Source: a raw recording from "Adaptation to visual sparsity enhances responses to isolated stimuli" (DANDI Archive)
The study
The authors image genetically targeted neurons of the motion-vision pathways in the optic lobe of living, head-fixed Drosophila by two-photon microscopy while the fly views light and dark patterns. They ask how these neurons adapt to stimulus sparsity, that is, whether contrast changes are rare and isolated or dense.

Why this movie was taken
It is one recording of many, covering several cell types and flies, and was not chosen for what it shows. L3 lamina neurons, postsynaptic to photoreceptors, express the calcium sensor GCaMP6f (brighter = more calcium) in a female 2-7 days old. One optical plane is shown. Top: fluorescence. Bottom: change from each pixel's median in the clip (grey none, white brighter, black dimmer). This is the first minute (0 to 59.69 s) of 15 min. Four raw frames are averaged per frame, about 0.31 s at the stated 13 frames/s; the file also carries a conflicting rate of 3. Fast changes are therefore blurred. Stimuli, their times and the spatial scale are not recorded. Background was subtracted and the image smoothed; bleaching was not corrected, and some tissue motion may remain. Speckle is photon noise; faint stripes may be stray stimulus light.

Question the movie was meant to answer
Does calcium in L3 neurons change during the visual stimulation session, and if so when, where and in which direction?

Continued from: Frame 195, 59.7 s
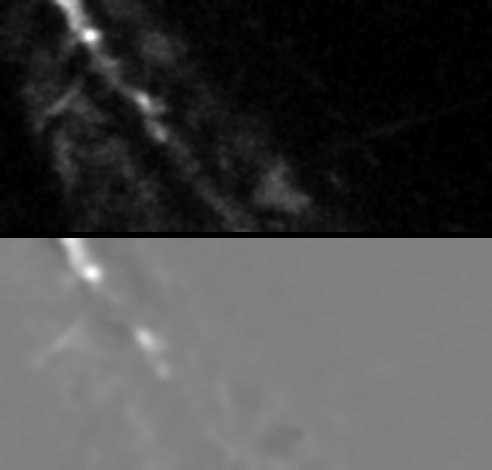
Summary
L3 neurons carry luminance signals from photoreceptors to the medulla, one cell per eye column. In earlier work light hyperpolarizes L3 and darkness depolarizes it, with sustained calcium responses in its terminals (PMC8967382). The beaded band here is probably a row of such terminals in layer M3.

Calcium began high, eased, and then rose and fell about every 2 s from 4.6 to 17 s, with all columns in step within about 0.1 s, as a repeatedly darkened field would produce. It stayed raised from 17.2 to 21.2 s. After 22.5 s the terminals were mostly low, notably from about 29 to 38.8 s, with brief responses between. Activity crossed the row from the side-process end to the far end at 26.8–27.4 s and 56.3–56.9 s, and in reverse at 39.4–40.0 s and 46.2–47.1 s. Dark edges or bars moving in opposite directions could recruit the columns this way. A weak, unordered rise came near 52.5 s. From 57.8 to 59.7 s the whole row was raised again, most strongly at the side-process end.

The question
Yes, calcium changes in the L3 terminals, in both directions and reversibly: high at 0.0 s, cycling until about 17 s, raised to 21.2 s, low through most of 22.5–56 s apart from three brief passages and the weak rise, and raised again at the end. Frames at 39.4, 39.7 and 40.0 s best show the activity moving between columns. Another L3 fly shows the same 2 s cycling and passages near 27, 40, 47 and 56 s of its own recording, about 0.3 s later for most events, so these changes very probably follow a shared stimulus sequence rather than spontaneous activity or tissue motion. The strong late signal argues against serious bleaching, although the low level drifts down slowly. Focus shifts affect amplitudes. Without stimulus times, the link of high calcium to darkness and any adaptation to sparsity cannot be tested, and one minute shows no session-long trend.

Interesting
1. Activity crosses the row in either order within about 0.4–0.8 s, and the other fly's row is crossed in the same order at 40, 47 and 56 s. This probably reflects moving input to a retinotopic map; I am confident of the order, fairly sure of the moving stimulus. Align the recording with stimulus position, and vary bar direction and speed: the travel time should scale with speed.

2. During the 2 s cycles the side-process end keeps almost the same peak-to-trough swing, while the far end's swing roughly halves between 5 and 17 s. Local adaptation is possible, but slow loss from the focal plane or bleaching fits too. My confidence is low. Repeated full-field flashes with a calcium-insensitive red marker would separate these.

3. The isolated patch often loosens when the row is high and becomes compact when it falls, without a matching loss of brightness. Tissue movement or haze from the bright row is likely; a differently responding structure is possible. My confidence is moderate for the pattern and low for its cause. A red marker, volumetric imaging and video of the fly would test it.

